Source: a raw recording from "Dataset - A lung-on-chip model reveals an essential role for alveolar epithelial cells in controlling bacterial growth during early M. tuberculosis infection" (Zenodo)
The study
The authors infect a lung-on-chip containing alveolar epithelial cells with Mycobacterium tuberculosis, image it over time and extract fluorescence intensity with MATLAB code. Strain, treatment, host species, infected cell type and time since infection are not recorded for this file.

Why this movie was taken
It is one of many recordings collected to measure bacterial growth rates, not chosen for what it shows. Left: transmitted light, one z-plane (14 of 14 in frames 1-3, 11 in frames 4-8); small fixed rings are probably chip membrane pores. Right: same 83 x 64 µm area, maximum projection of 14 planes 5 µm apart. Green: inferred fluorescent bacteria; single rods are unresolved and the halo is out-of-focus light. Magenta: second fluorescence channel, label unknown. 0.216 µm per pixel before 3x enlargement. Steps are inferred to be 4.5 h: frames 1-3 cover 0-9 h, then a gap of unknown length, then frames 4-8 cover 18 h. Focus, position and brightness can jump at the gap; in frames 1-3 green lies at the stack's end and may look too dim or blurred. Contrast is fixed over time; background is subtracted.

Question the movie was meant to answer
Does the green signal's intensity or extent change over time within each acquisition, and if so, how?

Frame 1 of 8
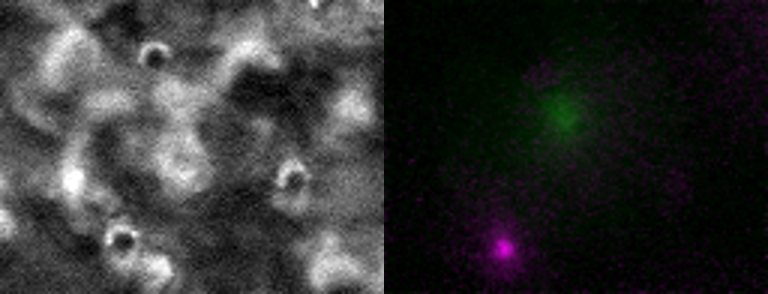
The system is an alveolar epithelial layer in a lung-on-chip, infected with Mycobacterium tuberculosis. Alveolar epithelium normally forms a thin gas-exchange barrier whose type II cells secrete surfactant. In other work, inhaled bacilli are taken up mainly by macrophages but can also enter epithelial cells, where a waxy envelope and the ESX-1 secretion system help them survive and damage phagosomes. M. tuberculosis divides slowly, roughly once a day in rich medium, so a 4.5 h step should capture only part of a cell cycle. The experiment asks whether the bacterial reporter rises, holds or falls, as a proxy for the balance between growth and loss.

At the start, the bacteria form one faint, diffuse focus, consistent with a small cluster, although their position at the end of the stack could make a larger group look dim. Transmitted light shows crowded, uneven cellular material around probable membrane pores, without clear cell borders, so neither the host cell nor an intracellular location can be established. A compact second-channel source lies well away from the bacteria; it could be a labelled cell, debris or an autofluorescent body. This frame supplies the baseline, and says nothing yet about growth.

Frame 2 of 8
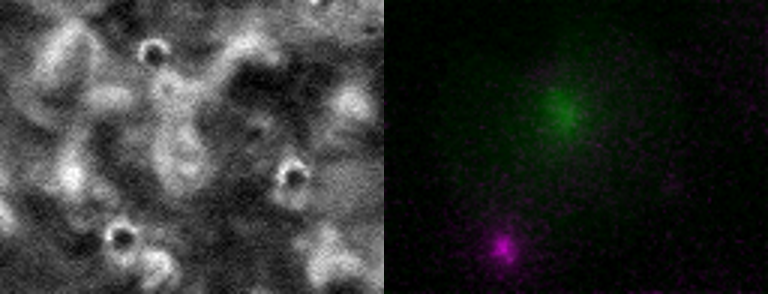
The bacterial cluster stays in place and its core gives about 23% more reporter signal, while the haze around it brightens without changing scale. At roughly one division a day, 4.5 h of unrestrained growth would add only about 15% to bacterial mass, so growth could explain most of this rise, and higher reporter output per cell would look the same. An unchanged haze argues against a large focus shift, though the bacteria lie at the end of the stack and small shifts remain possible. One step cannot establish replication. The second-channel source, which lies at the lower pore, dims slightly and becomes a little less compact, so the two signals move in opposite directions.

The host layer keeps its overall arrangement around the pores. It changes most in the elongated mass that underlies the bacteria, where bright and dark texture is redistributed, and a faint dark spot begins to show among the pores. That suggests limited local remodelling, probably by living cells, although focus could contribute. No cell visibly detaches or collapses, and the bacterial focus neither splits nor spreads to a second site, so there is no sign of dispersal.

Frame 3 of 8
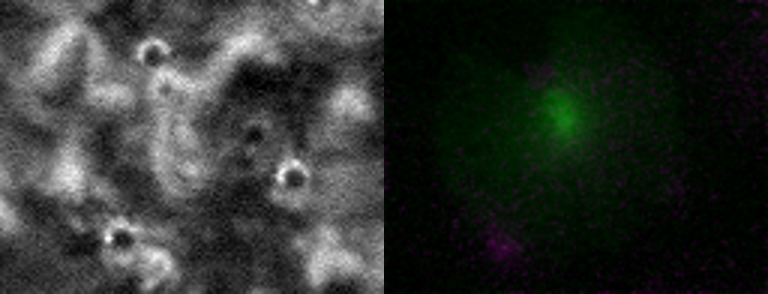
The bacterial cluster again gives more reporter signal from the same place, up by nearly 30% in this step and about 1.6-fold over 9 h. Two successive rises favour bacterial accumulation or increased reporter output over random flicker. At about one division a day, 9 h of unrestrained growth would add only about 30%, so the bacteria are either multiplying faster than that, with a doubling time near 14 h if growth explains everything, or making more reporter each. Core and haze rise in proportion and the haze keeps its scale, so a changing focus probably contributes little. The haze is out-of-focus light and does not show bacteria spreading.

The second-channel source dims about threefold while the bacteria brighten, so a uniform change in illumination cannot explain both. Bleaching, loss of label or movement out of the imaged depth are all possible; without knowing the label, this cannot be read as host-cell death. The host layer largely keeps its arrangement, but the elongated mass under the bacteria develops a clearer rim, perhaps a cell changing shape or height. The small dark spot among the pores deepens. It may be a pore exposed as overlying cell material shifts, or one brought into view by a slight focus change.

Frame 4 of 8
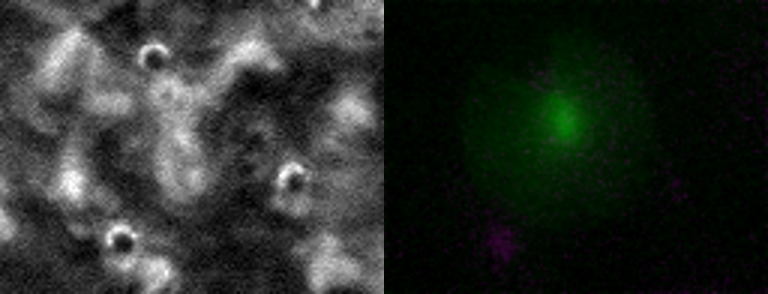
The bacterial cluster persists across the gap in the same place relative to the pores and host material, so it was neither cleared nor carried off. A fixed site suggests bacilli held in or on a stationary cell, probably within the layer, although a macrophage that has settled would look the same. The core is about as bright as before, and the haze is rounder, more sharply edged and nearly a fifth smaller, which fits a changed focal position and not a change in bacterial extent. Since both the gap and the refocusing are unknown, this signal cannot show whether the bacteria grew, held or declined; it is a fresh baseline.

The host layer also keeps its main masses around the same pores. That argues against wholesale detachment or cell loss, and fits a slowly remodelling layer or a short gap. Many outlines soften or sharpen together, and the mass under the bacteria loses the rim it had gained, as expected when a different depth is shown, so these differences cannot be read as cell movement. The small dark spot among the pores is fainter for perhaps the same reason. The second-channel source remains, dim and diffuse.

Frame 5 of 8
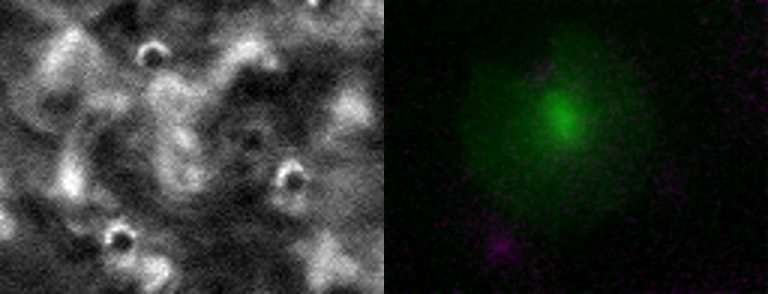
The bacteria give about 29% more reporter signal over this 4.5 h step, roughly twice the 15% expected at one division a day. The core and the surrounding haze brighten together, while the haze keeps its scale and the core keeps its size and slightly elongated shape. Better focus alone might sharpen the core, but would be less likely to lift both and leave the haze unchanged. This makes bacterial accumulation plausible, although higher reporter output per bacterium would look the same. The extra bacilli, if that is what they are, must fit within a cluster whose outline at this resolution has not grown. The bacteria stay in place, with no clear second focus.

The host material is almost unchanged. The same masses, the dark rounded hollow beside one of them and the pores all persist, with only slight changes in texture; a thin curved band beside the hollow becomes a little more distinct. The bacterial signal therefore rises over a layer that is close to still, without visible retraction, detachment or collapse. The dark spot among the pores is somewhat clearer. The second-channel source is still dim but slightly more compact.

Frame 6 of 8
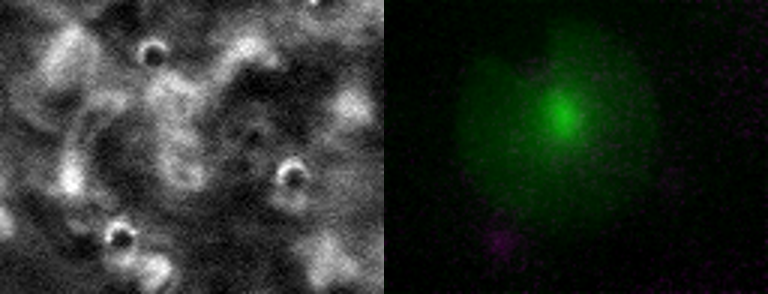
The bacterial cluster keeps gaining reporter signal, by about 30% again and its second rise in a row since the gap, which strengthens the case for net accumulation, with growth outpacing loss. The core and the haze brighten together while the haze's edge moves out only slightly. Defocus alone would spread the haze thinner, so the bacteria are probably emitting more light in total. More reporter per bacillus remains possible. The core keeps nearly the same area, so any added bacilli are packed into the existing cluster or stacked in depth, where this view cannot separate them. It stays at one site, with no visible dispersal.

The host layer is again nearly still around steady pores. The dark hollow and the curved band beside it both persist, so they are probably stable features of the cells there. The clearest change is a modest one in the elongated mass under the bacteria, which loses some brightness along one side, perhaps a cell altering its shape or thickness. There is no wholesale detachment near the bacteria. The second-channel source is fainter and more diffuse again, so its slight compaction was not a trend.

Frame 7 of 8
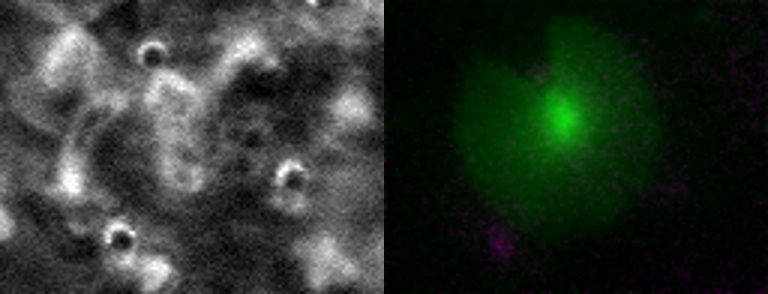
The bacterial cluster gains reporter signal for a third step running, again by nearly 30%, so net accumulation over these 13.5 h is the best reading, with growth probably outpacing killing or loss. The signal has now slightly more than doubled since the gap, whereas one division a day would add only about 50%. Equal proportional steps are what exponential growth would give, here with a doubling time near 12 h. That is fast for M. tuberculosis, usually put at 18-24 h, but within the range of under 10 to over 70 h found among bacilli in single macrophages (PMC13522540). Rising reporter output per bacillus could account for part of it. The haze's notch keeps its place and shape, which argues against a large focus shift, and the core has hardly widened.

A second, very faint focus is now distinct about 37 µm from the cluster and outside its haze. It could be a few bacilli growing enough to be seen, or bacilli newly arrived, but no movement between the two sites is visible. In the host layer, the elongated mass under the bacteria begins to show a brighter rim and a darker interior, while the curved band and the rest of the layer hold still. Nothing collapses or detaches. The second-channel source barely changes.

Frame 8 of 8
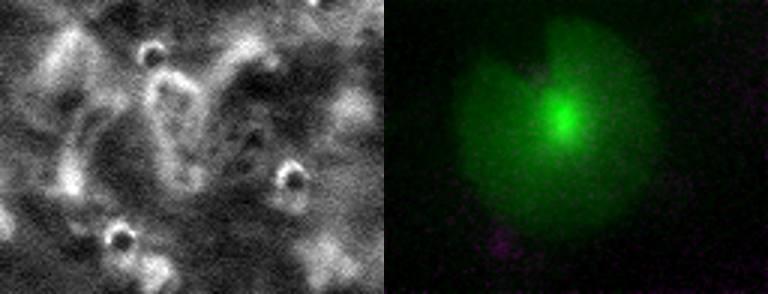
The bacterial cluster is still gaining reporter signal at the end of the recording, by a further 29% and its fourth rise in a row, with no plateau or decline. Over these 18 h the core has brightened about 2.8-fold, a doubling time near 12 h if the steps are 4.5 h and signal tracks bacterial mass; one division a day would have added about 70%. The simplest reading is growth outpacing killing, faster than is usual for this species, or growth combined with more reporter per bacillus. The haze keeps its notch and nearly its outline, so refocusing explains little of the rise. The core is now modestly wider, the first clear gain in its extent. The very faint second focus persists and is slightly brighter, so it is probably a real object, perhaps a few bacilli.

The elongated host mass under the bacteria changes more than any other part of the layer: a clear bright rim now surrounds a darker interior. Because the neighbouring masses and the curved band hardly alter, this is probably a local change in a cell's shape or height, or in the bacterial mass itself, more than a focus effect. Nothing visibly detaches, though host viability is untested. The second-channel source fades slightly, within its earlier fluctuations.

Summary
Bacterial accumulation at a host site reflects replication minus killing and loss. Here, a main *M. tuberculosis* cluster gains reporter signal in both acquisitions and stays in one place within the lung-on-chip layer. From 0 to 9 h (frames 1-3) its core brightens about 1.6-fold. The cluster is still there after a gap of unknown length. It then brightens by nearly 30% at every step for 18 h (frames 4-8), about 2.8-fold in all, without plateau or decline, as core and haze rise together.

The simplest reading is growth outpacing loss, with an apparent doubling time near 12 h in frames 4-8 if steps are 4.5 h. That is faster than the usual 18-24 h, although doubling times from under 10 to over 70 h occur among bacilli in single macrophages (PMC13522540). More reporter per bacillus could supply part of the rise. Most of the host layer holds still around fixed pores, but the mass under the bacteria gains a bright rim, so the bacteria increase without visible destruction of the layer. Neither the host cell type nor an intracellular location can be established.

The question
Yes, the bacterial signal increases in both acquisitions. The movie answers clearly for intensity: steps of 23-31% within each acquisition, with the haze nearly unchanged in scale, so a focus change is unlikely to explain the rise. Frames 1-3 are slightly less secure because the bacteria lie at the end of the stack. Clusters in neighbouring crops rise about 2.1- to 4.0-fold over frames 4-8, so a shared factor such as illumination may contribute, but the second channel does not rise with them. Extent changes little: the core's half-brightness area grows only about a fifth, almost all in the last step, and the haze is not bacterial area. One very faint second focus becomes distinct in frames 7-8. As a measure of replication the answer is partial, since reporter output per bacillus is unknown, and brightness across the gap cannot be compared.

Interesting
1. The bacterial core overlies the elongated host mass beside the upper pore, and that mass is where the layer changes most in frames 7 and 8, gaining a bright rim and dark interior while its neighbours hardly alter. The infected cell may be rounding or thickening, or the bacterial mass itself may alter how light passes. I am fairly sure the change is local, but not of its cause: a similar rim built up in frames 1-3 and was lost on refocusing. Membrane and cell-type labels with confocal stacks would test this.

2. Light from the main cluster nearly triples but its visible area hardly grows. Bacilli may be packing tightly or stacking in depth, or each may be making more reporter. In another lung-on-chip study, bacilli in alveolar cells formed tightly packed cords (PMC10642369). The faint second focus, about 37 µm away, may be a few separate bacilli becoming bright enough to see; I am fairly sure it is real, but not that it came from the cluster. Finer stacks, a replication reporter and longer imaging would help.

3. The second-channel source lies at the lower pore, away from the bacteria, and dims about threefold between 4.5 and 9 h. Much weaker signal also marks the other two pores, so the source may be a cell process, or trapped or autofluorescent material, at a pore. A source in a neighbouring crop of this field stays bright over the same step, so a field-wide loss of illumination is unlikely. Confidence in the dimming is high, in any identity low. Identifying the label, adding a viability dye and imaging both sides of the membrane would help.

